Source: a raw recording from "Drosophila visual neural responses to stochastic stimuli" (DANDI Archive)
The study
The authors alter ion channel expression in single neuron types of the Drosophila motion-detection circuit and image direction-selective T4 (light edges) and T5 (dark edges) cells, to test how input timing sets speed tuning. T4 receives excitation from Mi1 and Tm3 and inhibition from Mi4 and CT1.

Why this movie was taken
It is one recording of many, from a female that is, going by its label (T4T5_GC6f_Mi1), a genetic control: Mi1 driver, no manipulation. Two-photon imaging (930 nm) of the optic lobe in a living fly; T4 and T5 express GCaMP6f, brighter when calcium rises. Left: fluorescence, fixed contrast. Right: dF/F against each pixel's 25th percentile in the clip, -40.6% (black) to +549.5% (white), so no change is dark grey; dim pixels damped. The clip is the first 780 of 11199 raw frames, 4 averaged per frame: 195 frames, about 0.31 s apart, 0 to 59.69 s (assuming 13 Hz). Visual stimuli were used in the session, but their content and times here are not stored. Stripes or uniform flicker are probably stray stimulus light. Stored frames appear motion-corrected, which can leave black margins and jumps; bleaching is uncorrected. Smoothed by 1 px; scale and orientation unknown.

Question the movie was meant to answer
When and where, if at all, does calcium change in T4 and T5 cells of a control fly during a visual stimulus session?

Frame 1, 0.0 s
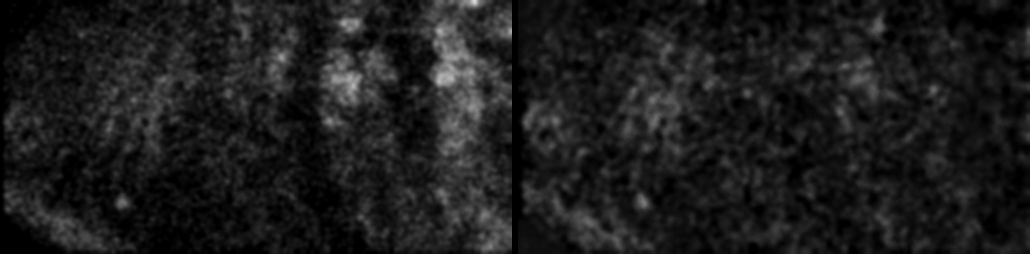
T4 and T5 cells are the fly's first strongly direction-selective neurons. From other work, T4 dendrites in the inner medulla compare excitation from Mi1 and Tm3 with offset, differently timed inhibition from Mi4 and CT1, so that a light edge moving in the preferred direction depolarizes the cell most. T5 does the equivalent for dark edges in the lobula. Both send axons to the lobula plate, where four layers each carry one direction (PMC5582866). Depolarization admits calcium, and GCaMP6f brightens within a fraction of a second, outlasting the voltage change. The study asks whether input timing sets the preferred speed; this fly, with an unmanipulated Mi1, should show the normal response.

At this moment part of the T4/T5 arbor is already above rest. The bright outer band at the tissue border, with rounded profiles, is probably the cell-body layer, since T4 and T5 somata lie in the lobula plate cortex and their fibres cross the lobula plate to reach the chiasm (PMC6797552). The inner band, and fainter strips beyond it, are then probably axon terminals in lobula plate layers, and the dim region of thin parallel neurites farther in is probably fibres entering the chiasm. The cell bodies are close to baseline, but the upper inner band and the thin neurites sit roughly 50 to 110% above it. That suggests calcium activity, though settling of the tissue, unbleached indicator or noise could contribute, and one frame cannot decide.

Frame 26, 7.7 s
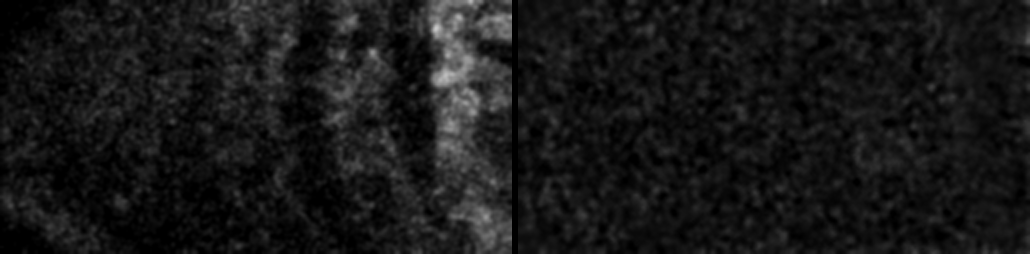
The T4 and T5 cells give a brief response in the first second and then settle to rest. At 0.3 s calcium peaks in several places at once: the fan of thin neurites, probably axons (about +250%), boutons in the upper part of the faint strip next to the inner band (+240%) and a cluster near the inner band's upper end (+230%), with a smaller rise in the clumps below it. By 0.6 s these have fallen by about half, a few fibres and the middle of the inner band peaking slightly later, and by 1.2 to 1.5 s most are near baseline. Paired rises in axons and boutons fit depolarized cells whose calcium channels then close while pumps and exchangers clear the calcium. The recording may have begun during a response, or scan onset may have evoked one.

The inner band then dims more slowly, over several seconds, while the cell-body layer keeps its brightness. That difference argues against uniform bleaching alone; slow calcium decline, or the tissue settling into a stable plane over the first two seconds, is more likely. Through 7.7 s no terminal shows a renewed rise, so the T4 and T5 cells probably stay below the level that opens many calcium channels.

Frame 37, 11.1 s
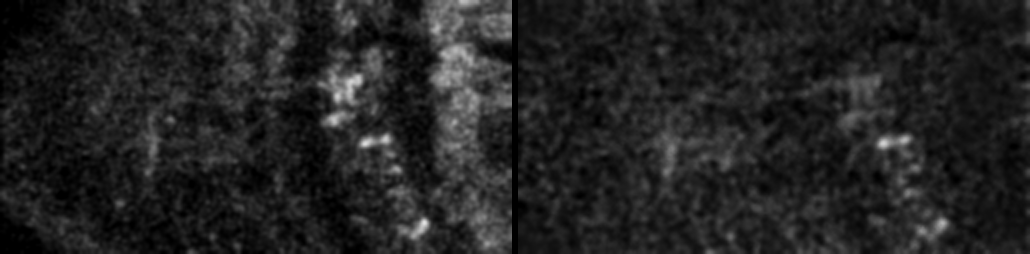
Small groups of T4 and T5 neurites now raise calcium in turn, ending the quiet period. A spot low in the far faint strip rises by 9.2 s, peaks near +190% at 9.5 s and fades, with fainter neurites nearby following by 9.8 s. A cluster in the inner band begins to rise at 10.2 s, and by 10.5 s it is active together with thin curved processes farther in and a diffuse patch beside them. By 11.1 s the cluster and the upper part of the curve have dimmed while a beaded row lower in the inner band lights up; its far end was already weakly active from about 9.2 s.

The sharp neurite outlines and the unchanged cell-body layer argue against stray light or a focus shift. Sequential activity fits an edge crossing the retinotopic map and depolarizing different columns, opening calcium channels in each, but the stimulus is unknown. The beads are probably axonal boutons, and the curved processes probably axons running in from the chiasm toward them. The cell bodies stay at baseline; somata lie far from the synaptic sites and have a large volume to fill, so calcium there would be expected to lag and stay small.

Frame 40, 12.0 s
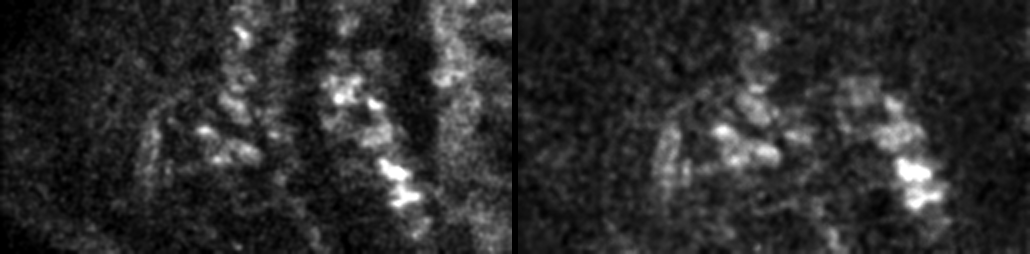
T4 and T5 calcium activity now becomes strong and spreads to more cells. Along the inner band, the far end of the beaded row peaks at 11.4 s. Two neighbouring bouton clusters follow at 11.7 s, approaching the top of the dF/F scale (about +550%), and terminals farther back along the band join by 12.0 s as the far end dims. This order, running away from the band's lower end within about 0.6 s, fits a moving edge recruiting successive retinotopic columns, with calcium entering the depolarized terminals, though a stimulus with several edges or unequal response delays could also produce it.

A thin, straight neurite crossing toward the inner band lights up at 11.4 s and fades by 12.0 s; it is probably an axon. Several clumps in the far faint strip jump abruptly at 12.0 s, from roughly +85% to +290% within 0.3 s, beside the re-activated curved processes. That strip runs parallel to the inner band, so its clumps are probably terminals in another lobula plate layer, driven slightly later. The cell-body layer shows no rise yet.

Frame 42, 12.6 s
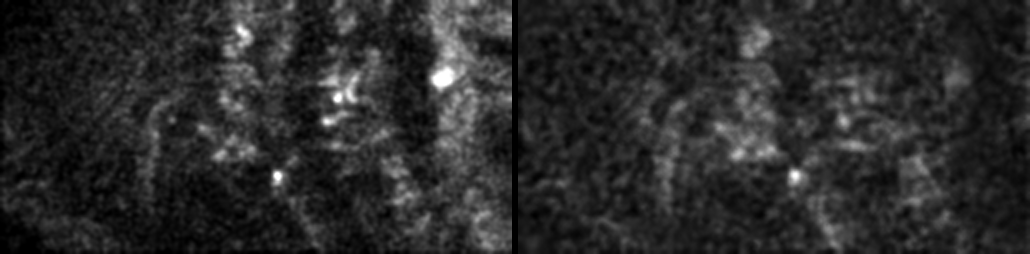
The strong T4/T5 response falls quickly, over about 0.6 s, as activity moves to its last sites. In the inner band, the brightest bouton clusters drop from above +400% to between +210 and +310% by 12.3 s and to about +120 to +195% by 12.6 s. The clumps in the far faint strip hold to 12.3 s, then dim. If the edge has left these columns, calcium channels would close while pumps and exchangers clear calcium, a fall GCaMP6f can follow.

New sites also rise: a compact swelling in the near faint strip, on a thin neurite, reaches about +320% by 12.6 s, and a small rounded profile at the edge of the cell-body layer, its first clear rise, grows to about +150%. The swelling is probably a bouton of a later-driven cell in another layer. The profile is probably a small cell body or its neurite, in which calcium arrives later than in terminals. An oblique neurite appears only at 12.3 s, and thin processes replace the inner band's clumps. The rest of the cell-body layer keeps its outlines, so these exchanges are more likely a change in which cells are active than a displaced plane, and the edge-sweep reading stands.

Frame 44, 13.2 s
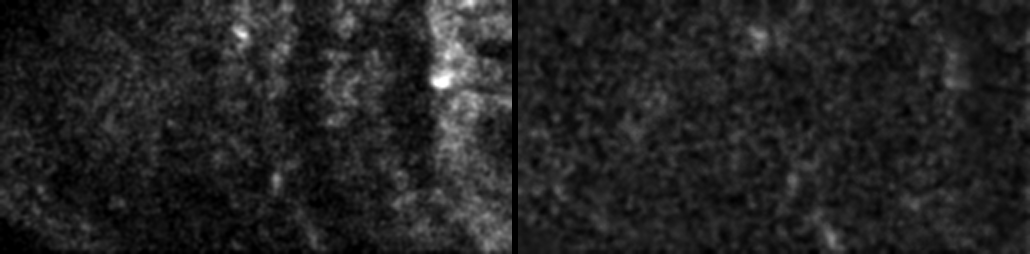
The T4 and T5 cells return almost completely to their low-calcium state, in both strips of terminals together. The far strip's lower clumps, the curved process and the inner band's thin neurites lose most of their dF/F by 12.9 s and are near baseline by 13.2 s. The compact swelling in the near strip falls in two steps, to about a third of its peak. With drive gone, calcium channels probably close and pumps and exchangers restore resting calcium; a fall over a few tenths of a second is plausible for GCaMP6f. The shared timing suggests that drive ended across many columns, rather than an edge leaving them one by one.

A few sites lag. The far strip's uppermost clump is still at its peak at 12.9 s before weakening, as if its cells were driven last. The rounded profile in the cell-body layer is also still near its peak at 12.9 s and has lost only about a third by 13.2 s. Slow clearance would fit a compartment with more volume per membrane area than a bouton. The rest of that layer keeps its outlines and brightness, which argues against a general loss of signal or focus.

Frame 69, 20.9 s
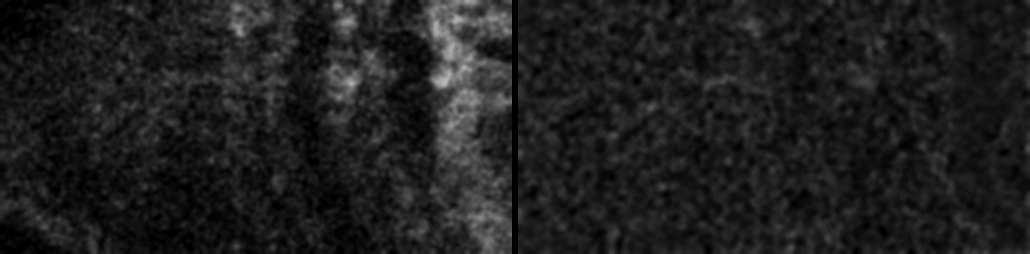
The T4 and T5 terminals complete their recovery and then rest for about five seconds, while one site in the cell-body layer recovers far more slowly. By 14.5 s the uppermost clump of the far strip, the compact swelling and the oblique neurite have fallen to near baseline, and no terminal departs clearly from it through 19.7 s. Calcium has been cleared, and whatever excitation arrives probably stays too weak to open many calcium channels. The quiet could be a gap between stimuli or a stimulus these cells do not prefer.

The rounded profile at the edge of the cell-body layer halves between 12.9 and about 13.7 s, but keeps a tail near +40% until about 17 s, settling at its earlier level only by about 19 s. Its fixed position and smooth decline point to calcium being cleared slowly, as expected of a compartment larger than a bouton.

At 20.9 s a thin curved process and a clump in the inner band rise faintly. The cell-body layer's outlines are unchanged, so a plane shift is not evident, but one faint frame could be noise as easily as a few cells beginning to depolarize.

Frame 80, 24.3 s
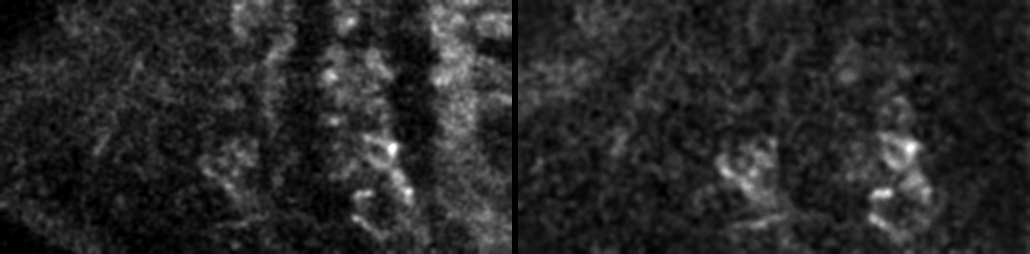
The T4 and T5 cells stay quiet until about 23.1 s, then local calcium activity returns. The faint signal at 20.9 s was gone by 21.5 s, so it was not the start of a response. From 23.4 s a streak brightens at the lower end of the far faint strip, joined at 23.7 s by a separate spot at its upper end, with the inner band's lower end weakly raised. By 24.3 s the spot has faded, and strong activity occupies both the far strip and the inner band farther along from their lower ends. In the inner band it is strongest on the side facing the cell bodies.

This parallel advance away from the lower ends fits an edge depolarizing neighbouring retinotopic columns and opening calcium channels, though the separate early spot suggests drive was not one simple sweep. Two strips moving together fits two lobula plate layers that share a retinotopic map. The inner band's ring-like outlines are probably active terminals around unlabelled profiles, perhaps tangential-cell processes.

The cell-body layer shows no rise and keeps its outlines, so the new signal is calcium entry rather than a shift of the imaged plane.

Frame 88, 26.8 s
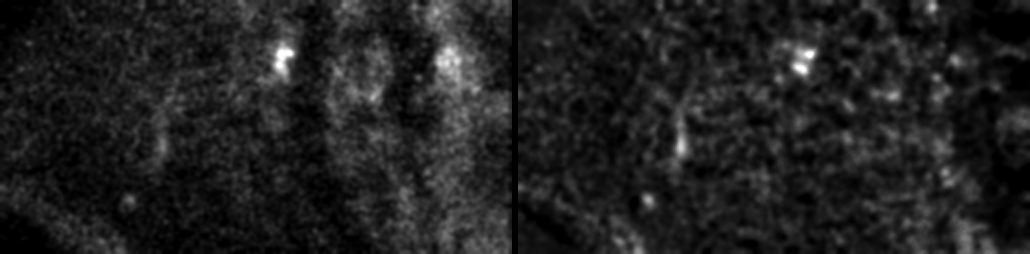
T4 and T5 calcium activity moves between layers and retinotopic positions. In the inner band, on the side facing the cell bodies, the strongest signal reaches still farther from the lower end by 24.6 s (about +300%), then collapses to roughly +120% by 25.2 s, while the far strip's lower clumps fade too. From 24.9 s a cluster in the upper part of the near faint strip, a different strip from those clumps, begins to rise; it peaks near +390% at 25.8 s and stays bright through 26.8 s, with no matching rise in the inner band. Sustained or repeated depolarization probably keeps calcium entering these terminals, whereas the inner band's cells lose their drive. A switch to a layer with another preferred direction could explain this, but the stimulus is unknown.

Thin, roughly parallel neurites in the fan brighten alongside the cluster from 24.9 s, while the plane is still steady; they are probably axons of the same or neighbouring cells. From 26.5 s the outlines of the cell-body layer blur and change, and at 26.8 s they hardly match rest, so the imaged plane has shifted. The brighter spot in that layer at 26.8 s is therefore weak evidence for calcium entry.

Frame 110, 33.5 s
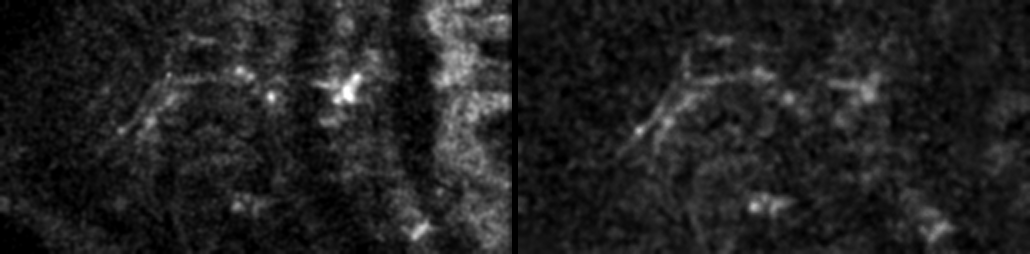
The T4 and T5 cells finish one response, rest, and then fire up in a different set of neurites. The near strip's cluster stays raised at 28.0 s, weakens by 28.9 s and is near baseline by 30.2 s, as expected if depolarization ended and pumps and exchangers cleared the calcium. The cell-body layer regains its outlines by 28.0 s, so the plane has returned from its 26.8 s displacement. The parallel neurites fade over the same second; they had been active before the displacement, so they remain probable axons.

From about 32.6 s a new response begins with a spot low in the far strip, which climbs steadily to about +210% at 33.5 s, joined from 33.2 s by the inner band's lower end. At 33.5 s branched neurites light up abruptly, arching toward varicosities in the far strip, with a cluster in the inner band rising to about +230%. These are probably axons and boutons of driven cells at separate retinotopic positions. The gradual start at the lower end and the abrupt spread elsewhere fit a new stimulus rather than one edge sweeping along the map.

Some profiles in the cell-body layer also brighten slightly at 33.5 s, perhaps the start of calcium entry in those cells.

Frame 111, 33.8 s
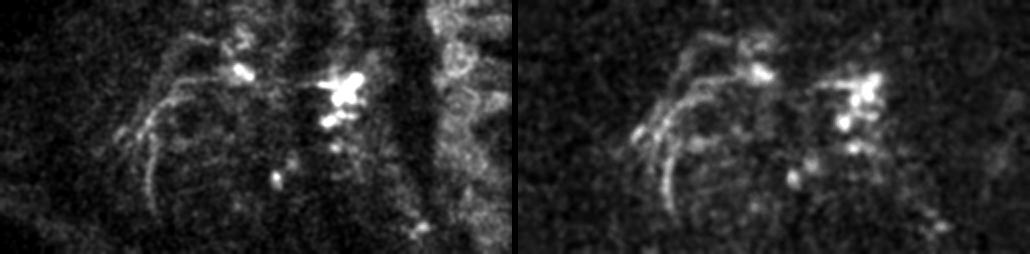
The T4 and T5 response builds strongly within a third of a second, as neighbouring terminals join those already active. In the inner band, the cluster seen at 33.5 s more than doubles, to about +510%, near the top of the dF/F scale. Separate boutons farther along the band also light up, while the thin neurite running into the cluster brightens over a longer stretch. This fits a depolarized axon feeding calcium entry at its boutons, with adjacent columns recruited by growing drive or a moving edge.

A varicosity in the far strip also brightens strongly, to about +420%, as do several arching neurites leading toward it, supporting the view that these are axons of active cells. In the near strip, two swellings appear that were at baseline a frame earlier.

Other sites weaken: the inner band's lower end dims a little, and the far strip's lower cluster falls by about a third. Drive may have moved between cells. In the cell-body layer some profiles now stand out as rings with dark centres and are modestly raised, by up to about 80%, while others stay at baseline. Rings fit cytoplasmic indicator around unlabelled nuclei, and the selective rise suggests calcium is entering some of the driven cells' somata.

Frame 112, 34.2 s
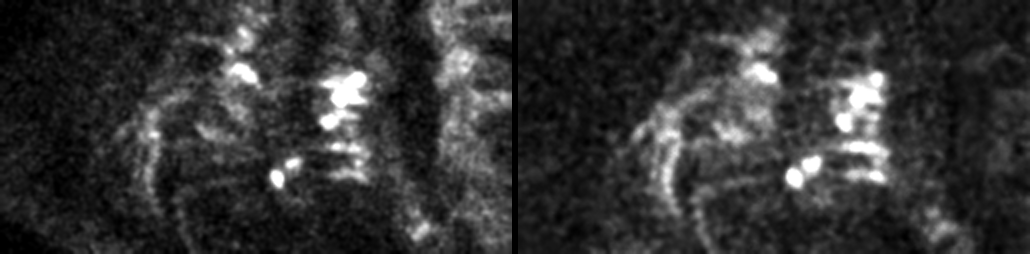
The T4 and T5 response keeps growing, recruiting more terminals in the inner band while those already active stay near the top of the dF/F scale. Two short, parallel processes brighten strongly farther along the band from the main cluster, toward its lower end. In the same step, the two swellings in the near faint strip rise from about +250% to about +500%. Their growth in place favours real calcium entry over a plane shift. Recruitment at similar levels of both strips fits an edge reaching new retinotopic columns, though unequal response delays to one stimulus could do the same.

A thin neurite now leads from these swellings toward the fan and bends away, as expected of an axon feeding boutons. The upper arching neurites and the process entering the main cluster dim while their boutons stay bright; thin processes, with more membrane for their volume, may clear calcium faster.

In the cell-body layer, one ring-shaped profile has risen to about +55% and continues to brighten while its neighbours do not. This later, smaller rise is what a soma would show if calcium enters it after the terminals.

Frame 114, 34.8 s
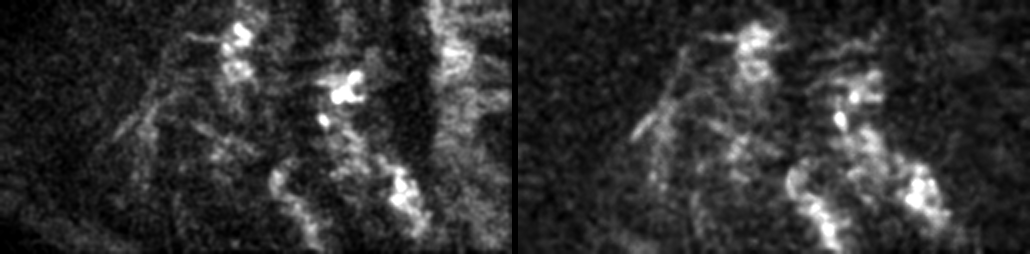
T4 and T5 activity moves along both the inner band and the near faint strip toward their lower ends, as newly driven terminals take up calcium and earlier ones recover. In the inner band, the lower end rises diffusely at 34.5 s and strongly, to as much as +490%, by 34.8 s, while the main cluster and parallel processes fall from the top of the scale; one small bouton stays there. In the near strip, a clump next to the two swellings lights up at 34.5 s, and by 34.8 s a row of boutons continues beyond it as the swellings fade.

This stepwise, parallel advance is the clearest support so far for an edge crossing retinotopic columns. It runs opposite to the advance near 24 s. That one followed the side of the inner band facing the cell bodies, whereas this one starts on the other side, so the band may hold two layers with opposite preferred directions, as layers 3 and 4 have in other work (upward and downward, PMC5582866). Both paths share the lower end, so the split is not clean. The far strip's uppermost cluster is still near its peak, and activity there moved the other way, from a lower varicosity at 34.2 s to this cluster at 34.5 to 34.8 s.

The arching neurites dim too, probably as their cells lose drive. In the cell-body layer, one ring-shaped soma peaked at about +85% at 34.5 s, after the main terminals did.

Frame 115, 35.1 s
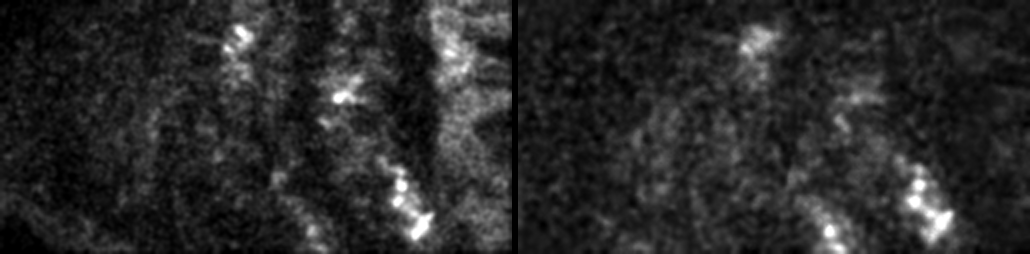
The T4 and T5 response contracts to the lower ends of the inner band and near faint strip, as cells driven earlier recover and the last-recruited terminals stay active. In the inner band, the small bouton at the top of the dF/F scale and the main cluster lose about half their signal within 0.3 s. The lower end remains strong, with its brightest terminals now farther along, where dF/F doubles to about +440%. In the near strip, the two swellings and the clump beyond them fall by half and only the lowest boutons stay bright. This order supports an edge leaving successive retinotopic columns, with calcium channels closing and pumps and exchangers clearing calcium.

The far strip's uppermost cluster weakens but persists, so one edge still does not explain everything. The arching neurites vanish almost together, as expected if thin axons clear calcium quickly once drive ends. The cell-body layer keeps its outlines, and its brightest soma declines more slowly than the terminals, so the collapse is real clearance rather than lost focus.

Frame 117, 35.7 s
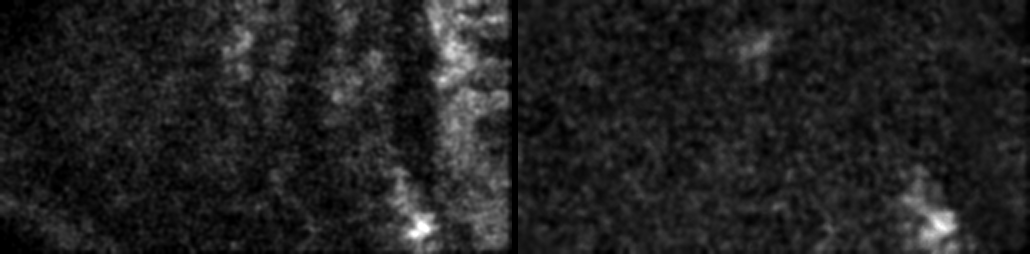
The T4 and T5 response is ending, and calcium clears in roughly the order in which the terminals were recruited. In the inner band, the main cluster is almost at baseline by 35.4 s. The lower-end boutons nearest it are still near +280% at 35.4 s and fall by about half by 35.7 s, while the lowest clump peaks at about +520% at 35.4 s and is only slightly reduced. This fits an edge that has left the earlier columns, with calcium channels closing and pumps and exchangers restoring rest. The lowest clump was also the last to peak, so its late recovery follows its late recruitment.

The near strip's lowest boutons collapse faster, from strong at 35.1 s to a weak remnant by 35.7 s, so the strips no longer behave alike; their cells may have lost drive earlier. The far strip's uppermost cluster instead declines steadily in place. The cell-body layer's outlines change little, favouring real calcium clearance, and its raised soma decays more slowly than the terminals.

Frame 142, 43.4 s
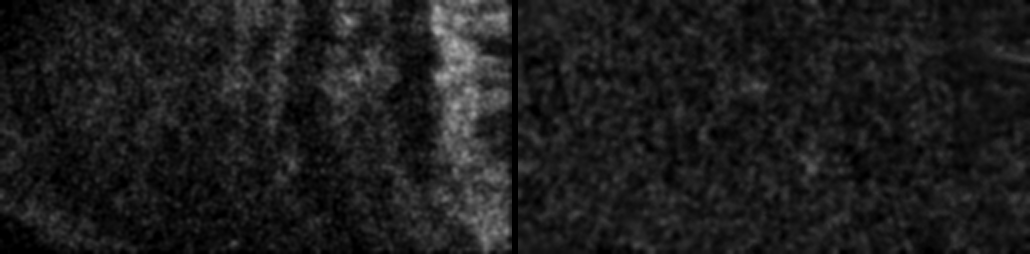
The T4 and T5 cells finish recovering and then rest for several seconds. The inner band's lowest clump shrinks to one small raised spot by 36.9 s, when the far strip's uppermost cluster is already weak. The clump keeps a tail of roughly 50 to 80% above baseline until about 38.5 s and is near baseline by about 40 s. These last sites probably belong to terminals where calcium entry has stopped and pumps and exchangers remove the remainder.

After that no bouton cluster shows a strong rise through 43.4 s. A few points in the far strip hover weakly above baseline between about 40 and 43 s, but they are small and dim, so noise, slight movement or faint spontaneous calcium are all possible. The outlines of the strips and the cell-body layer remain as before, so the silence is not lost focus; the cells are probably held below the level that opens many calcium channels. The earlier rests suggest responses separated by pauses, as with intermittent stimuli, although a continuous stimulus these cells do not prefer would look the same.

The thin streak at the outer band's edge at 43.4 s is faint, and slight tissue movement could produce it, so it is not yet evidence of a response.

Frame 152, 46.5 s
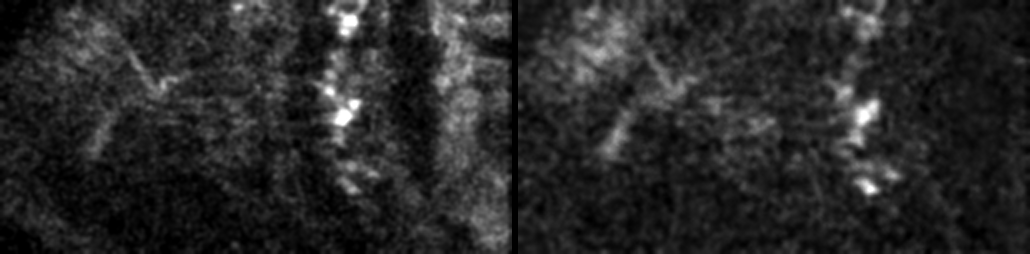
The T4 and T5 cells rest until about 45.5 s, extending the near-quiet to about six seconds, then depolarize in a new, widespread response. At 45.8 s a spot at the far strip's upper end rises clearly, with a weak rise in the inner band. At 46.2 s bouton clusters at the upper end and middle of the inner band reach +220 to +290%, and by 46.5 s a lower cluster joins them, the middle remaining brightest, while the early spot has faded. The upper and middle clusters start together, but the lower one follows about 0.3 s behind, so the response is beginning to move toward the lower end, as a fast edge crossing retinotopic columns would produce.

The faint strips rise only diffusely, so drive favours the inner band's layer, on the side away from the cell bodies. Far beyond the strips, a V-shaped neurite and an oblique process light up at 46.2 s and a diffuse patch spreads behind them by 46.5 s. The thin processes are probably axons of the driven cells; the patch could be many fibres in the chiasm or dendrites. The cell-body layer is unchanged in outline and brightness, so the imaged plane is steady and these neurites became visible because their calcium rose.

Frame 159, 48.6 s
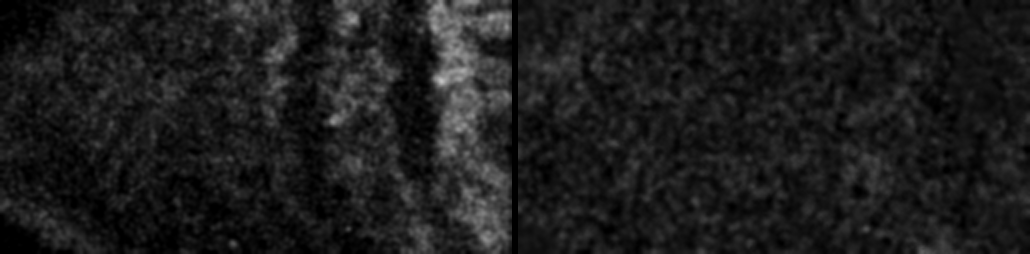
The T4 and T5 response moves down the inner band toward its lower end and then dies away, as earlier-driven terminals recover before later ones. The middle boutons fall from about +310% at 46.5 s to half that by 47.1 s. The lower boutons keep rising, from about +135% at 46.5 s to +390% at 47.4 s, before dropping to a weak remnant at 48.0 s and near baseline by 48.6 s. This order fits an edge crossing retinotopic columns, with calcium channels closing and pumps and exchangers clearing calcium behind it. The direction matches that near 34.8 s, and it again runs on the side of the inner band away from the cell bodies.

The distant patch intensifies at its far edge from 46.8 to 47.1 s, then fades with the V-shaped and oblique neurites. A thin neurite leading toward the inner band's lower end is raised from 47.1 to 48.0 s, probably an axon of late-driven cells. The cell-body layer keeps its outlines throughout, so the turnover of thin processes probably reports which cells are active.

